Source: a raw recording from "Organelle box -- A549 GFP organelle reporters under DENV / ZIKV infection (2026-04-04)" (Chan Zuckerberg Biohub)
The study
Live A549 human lung adenocarcinoma cells, each well carrying one GFP-tagged organelle marker, were imaged in 3D on a spinning-disk confocal under three conditions: uninfected, Dengue-virus-infected or Zika-virus-infected, one well each for this marker.

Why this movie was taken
It is one of nine fields of the Dengue well (A5), part of a systematic collection comparing organelles across conditions; it was not chosen for what it shows. Left panel: GFP-tagged PNPLA2, a marker for lipid droplets, as a maximum projection that may not span the whole cell depth, reduced in size, gamma 0.7, fixed contrast; the brightest parts can saturate. Right panel: label-free phase reconstructed from brightfield, one plane of the same field. 0.352 µm per pixel. Five frames, at 0, 6, 12, 18 and 24 h after the first; filming began a few hours after virus was added, dose not given. No channel reports which cells are infected. Cells can move, divide or detach unseen between frames. No correction for bleaching, drift or focus was added. Fields of one well may overlap and are not independent replicates.

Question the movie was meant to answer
Do the PNPLA2 signal and the cells' appearance in phase change over 24 h in the well given Dengue virus, and if so, how and in which cells?

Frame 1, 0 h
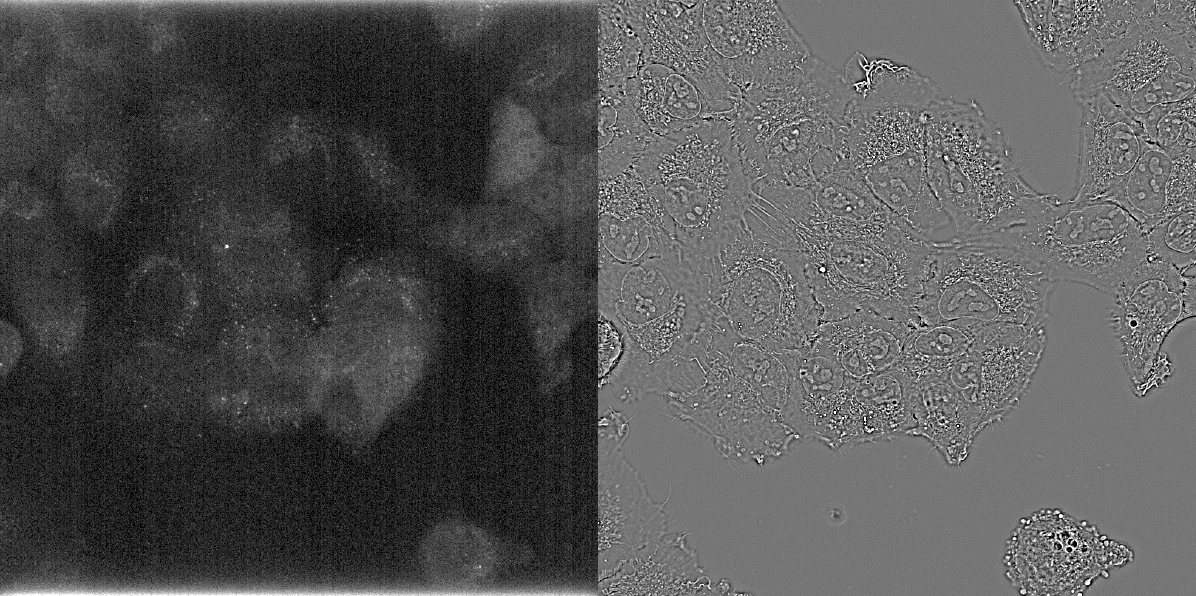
These A549 cells store surplus fatty acid as triglyceride in lipid droplets, which bud from the ER. PNPLA2 (ATGL) cuts the first fatty acid from that triglyceride at the droplet surface, feeding mitochondrial oxidation and membrane synthesis, so the tagged enzyme reports where lipase sits, not how much fat is stored or how fast it is broken down. In other work, Dengue virus remodels ER membranes to replicate its RNA and its capsid protein binds droplets; infected cells gained droplets in one study [PMC2760139] and consumed them by lipophagy in others [PMC3185800]. The experiment asks whether lipase distribution and cell condition shift as an infection could progress.

A few hours after virus addition, most cells look healthy: they form flat, cohesive epithelial islands, with smooth nuclei, distinct nucleoli and granular cytoplasm. PNPLA2 is faint and mostly diffuse, probably a cytosolic and ER pool plus some autofluorescence, with small puncta scattered through many cells and partly ringing several nuclei, consistent with enzyme on small droplets. Cells differ in diffuse level: the brightest single cell borders the upper gap in the neighbouring island, and a second bright group lies at the main island's lower margin, where thickness or expression could explain it. One isolated cell, more than 35 µm across, already carries a fringe of small blebs and a cluster of vacuoles, suggesting stress. This early, Dengue need not be the cause, and nothing here identifies infected cells.

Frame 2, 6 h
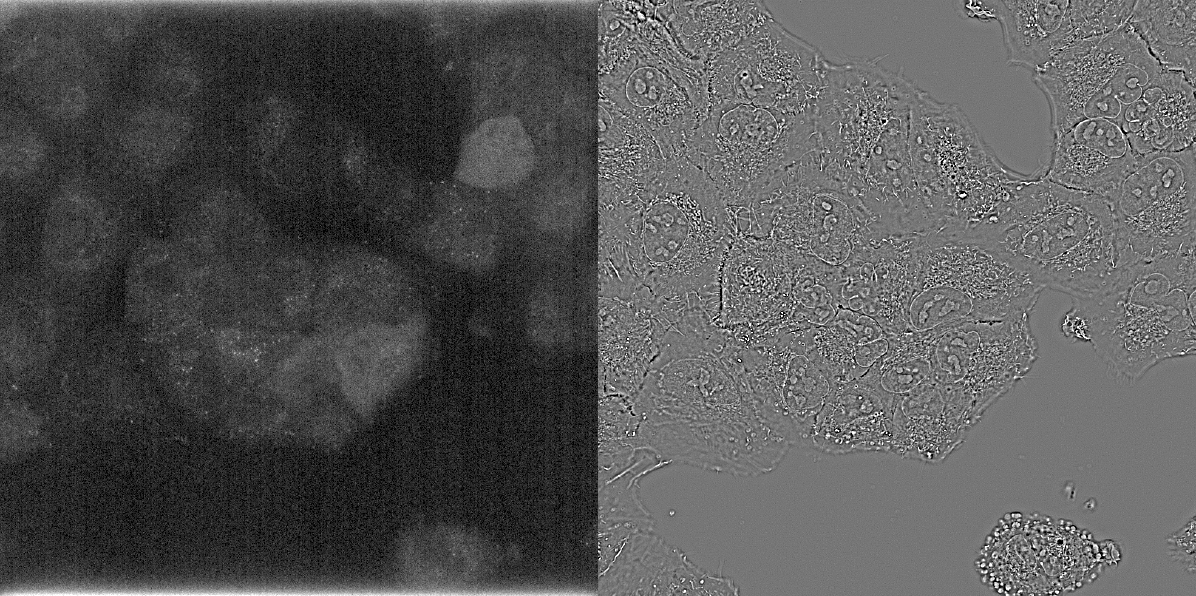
The monolayer keeps behaving like a healthy, migrating epithelium, with no change in cell condition across the population. The two islands, already linked at 0 h, now meet along a broader junction: the bridge between the cell-free gaps has widened from about 32 to 44 µm. A cell at the lower left margin has spread into a wide, thin sheet. Nuclei keep clear outlines and nucleoli.

PNPLA2 stays mostly diffuse, and its puncta have thinned out as well as regrouped: detectable spots per cell area are down by roughly a third, the ring around one nucleus is less distinct, and a cluster of small spots now sits in the island's lower centre. The diffuse signal has not dropped, so overall bleaching is an unlikely sole cause; lipase may have left droplets for the cytosol, droplets may have shrunk or moved along microtubules, or the focal plane may differ. Two uninfected fields lose some puncta over the same interval, so this need not be a response to virus. The bright cells at the lower margin and near the junction stay bright with abrupt edges against their neighbours, which favours cell-specific expression, though thickness may contribute.

The isolated cell is still attached and keeps its fringe of blebs, with fewer large vacuoles in view, so its stress persists without visible spread to the islands.

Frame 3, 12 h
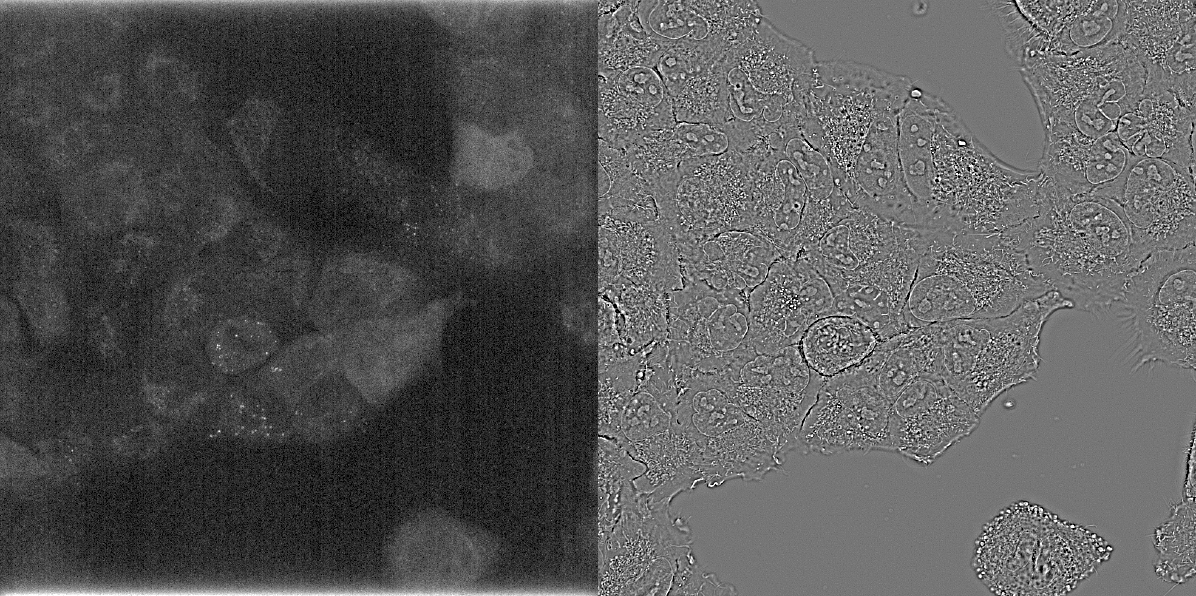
One cell inside the island has rounded up where PNPLA2 spots were clustered at 6 h, and its lipase now stands out in discrete puncta. In phase it has a sharp oval outline, about 27 by 21 µm, and its puncta lie mostly near the periphery around a dimmer centre. Mitotic rounding is a good candidate: cortical tension rounds the cell while the spindle pushes organelles outward. It is probably the cell that held the 6 h cluster, so the puncta were more likely rearranged than newly made. Without clearly resolved chromosomes, early death or detachment remains possible.

A neighbour at the lower margin also carries sharper, brighter puncta than at 6 h, probably lipase on droplets. More enzyme per droplet, droplet growth or a better focal plane could each explain this. Few cells show it: across the field the density of puncta is slightly lower than at 6 h, so this brightening is local and is not evidence of infection.

The bright margin cell has drawn out a pointed process, so migration continues. The isolated cell has become more angular and its large vacuoles are no longer evident, but small blebs still stud its whole margin. It has therefore stayed alive and attached for 12 h, which argues against rapid death, although its unusual surface has not recovered.

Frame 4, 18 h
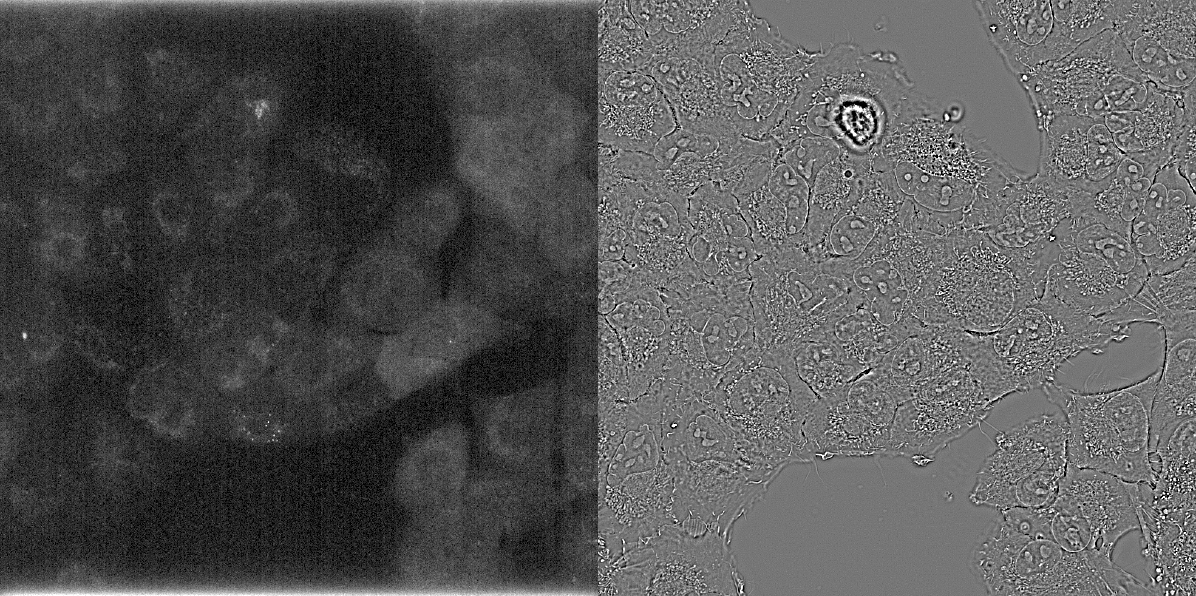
The epithelium keeps closing its gaps, so most cells remain motile and adherent. Cells around the formerly isolated one now form a cohesive group that reaches the main island, enclosing a small cell-free space. That cell cannot be traced individually, so it may have joined, moved or divided.

The round cell of 12 h has been replaced by flat, nucleated cells without obvious debris. Two adjoining cells at the site each hold a compact PNPLA2 patch; they could be daughters. This favours mitosis followed by respreading, although the gap between frames prevents assigning the pair.

At the upper island margin, a new compact, strongly refractile body about 15 µm across sits over a thin cell sheet, with a dense PNPLA2 focus. It is probably a shrunken, dying cell, with lipase concentrated by condensation or on clustered droplets; a rounded mitotic cell is less likely. One such event does not implicate Dengue.

Elsewhere PNPLA2 forms clearer perinuclear rings in several cells, probably ER-associated enzyme or small droplets, though focus may contribute. The lower-margin cell region keeps its puncta and the bright margin cell stays mostly diffuse, but across the field puncta are sparser than at 12 h while the diffuse signal holds. Lipase therefore appears less often concentrated in small spots, either because it has left droplets or droplets are smaller, or because weak spots lie out of focus.

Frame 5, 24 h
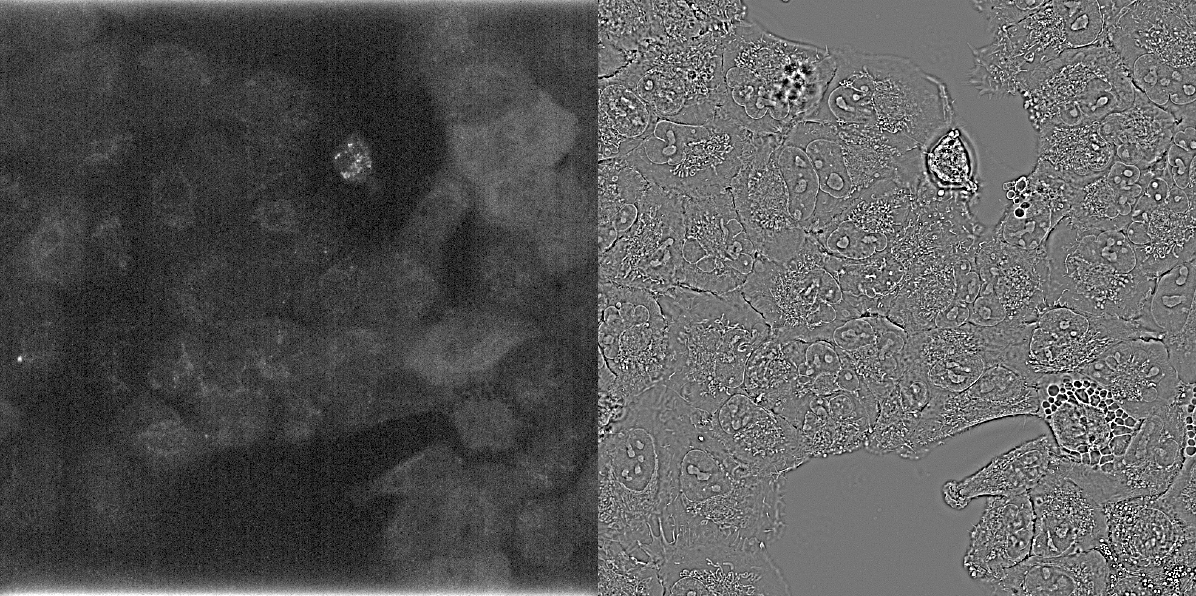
A few cells have become strongly vacuolated, the most extensive change in cell condition so far, while most of the epithelium stays flat and has filled the small enclosed gap. Near the island junction, one cell's central cytoplasm is surrounded by close-packed round vacuoles about 2–6 µm wide; smaller groups lie beside the upper gap and at the right edge. PNPLA2 stays diffuse in that cell's centre and is low in the vacuole zone, with no bright rims. This favours swollen endosomes, macropinosomes or dilated ER over lipase-coated droplets, though weak signal limits the test. Similar vacuolated cells are present at 24 h in other Dengue fields and a Zika field but not in two uninfected fields, so a virus-related effect is plausible. In other work, Zika causes ER-derived vacuolation [PMC6971992]; without an infection marker, and with one well per condition, the cause here stays open.

A compact cell at the upper margin carries many dense PNPLA2 puncta. It may be the 18 h body, displaced about 35 µm, or another stressed cell; if the same, it has not disintegrated. Another upper-margin cell contains dark round inclusions without matching PNPLA2 enrichment.

Elsewhere the lower-margin puncta have faded and short PNPLA2 streaks appear nearby, perhaps ER or clustered droplets. Puncta across the field are again sparser, although diffuse PNPLA2 has not fallen, so a broad loss of small lipase spots accompanies these local changes.

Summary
A549 cells store fatty acid as triglyceride in lipid droplets. PNPLA2 (ATGL) starts its release at the droplet surface, so the tag shows where the lipase sits, not how much fat is stored or broken down. From 0 to 24 h the cells behaved mainly as a motile, cohesive epithelium: islands already bridged at 0 h broadened their junction, and cells at the lower right formed a group reaching the main island by 18 h, its small enclosed gap filled by 24 h. Diffuse PNPLA2 held steady, but detectable puncta per cell area fell by about half to three quarters over 24 h. Against that decline, puncta sharpened in a few cells at 12 h, perinuclear rings showed at 18 h and short streaks at 24 h. One cell, probably mitotic, was round at 12 h and had been replaced by flat cells at 18 h. An isolated cell was blebbed from 0 to 12 h. A compact, probably stressed or dying cell with concentrated PNPLA2 appeared at 18 h, and a similar one was present at 24 h. Extensive vacuolation appeared in a few cells only at 24 h.

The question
The movie answers partly. Yes, both readouts change. PNPLA2 puncta become sparser across the field, and the same happens in two other fields of the Dengue well; two uninfected fields show a smaller fall per area, with total puncta nearly unchanged or slightly up. Locally, PNPLA2 stands out as puncta in a round cell and a lower-margin neighbour at 12 h, and is densely concentrated in compact upper-margin cells at 18 and 24 h. In phase, the clearest change is vacuolation at 24 h near the island junction, with smaller vacuole groups beside the upper gap and at the right edge; another upper-margin cell gains dark inclusions. Most cells stay flat and adherent. Vacuolated cells also appear at 24 h in other Dengue fields and a Zika field, but not in the two uninfected fields, which fits a virus-related effect without proving one: infection is unmarked, each condition has one well whose fields are not independent, and focus, bleaching and cell movement limit comparisons of weak signal.

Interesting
First, the vacuolated cell at 24 h keeps diffuse PNPLA2 in its centre but shows no bright vacuole rims. Its vacuoles are probably swollen endosomes, macropinosomes or dilated ER rather than lipase-coated droplets (moderate confidence, given weak signal). Dextran uptake, LAMP1 and ER markers, a neutral-lipid dye and Dengue NS3 or double-stranded RNA staining, alongside replicate uninfected wells, would test this.

Second, small PNPLA2 puncta thin out while the diffuse signal does not, which could mean that lipase leaves droplets or that droplets are consumed; a focus difference could also contribute (low confidence in mechanism). By contrast, PNPLA2 concentrates in compact cells at 18 and 24 h, through recruitment to clustered droplets or simple shrinkage; whether both frames show one cell is uncertain. Frequent full-depth imaging with a lipid dye, a caspase reporter and a volume marker would separate these.

Third, neighbouring cells differ in diffuse PNPLA2 with abrupt borders, and bright cells recur near the lower margin and the junction through 24 h, the junction patch covering more area by the end. Cell-specific expression, possibly inherited by daughters, is likely, though thickness contributes (moderate confidence). A second cytosolic reporter for ratio imaging, plus lineage tracking, would test it.

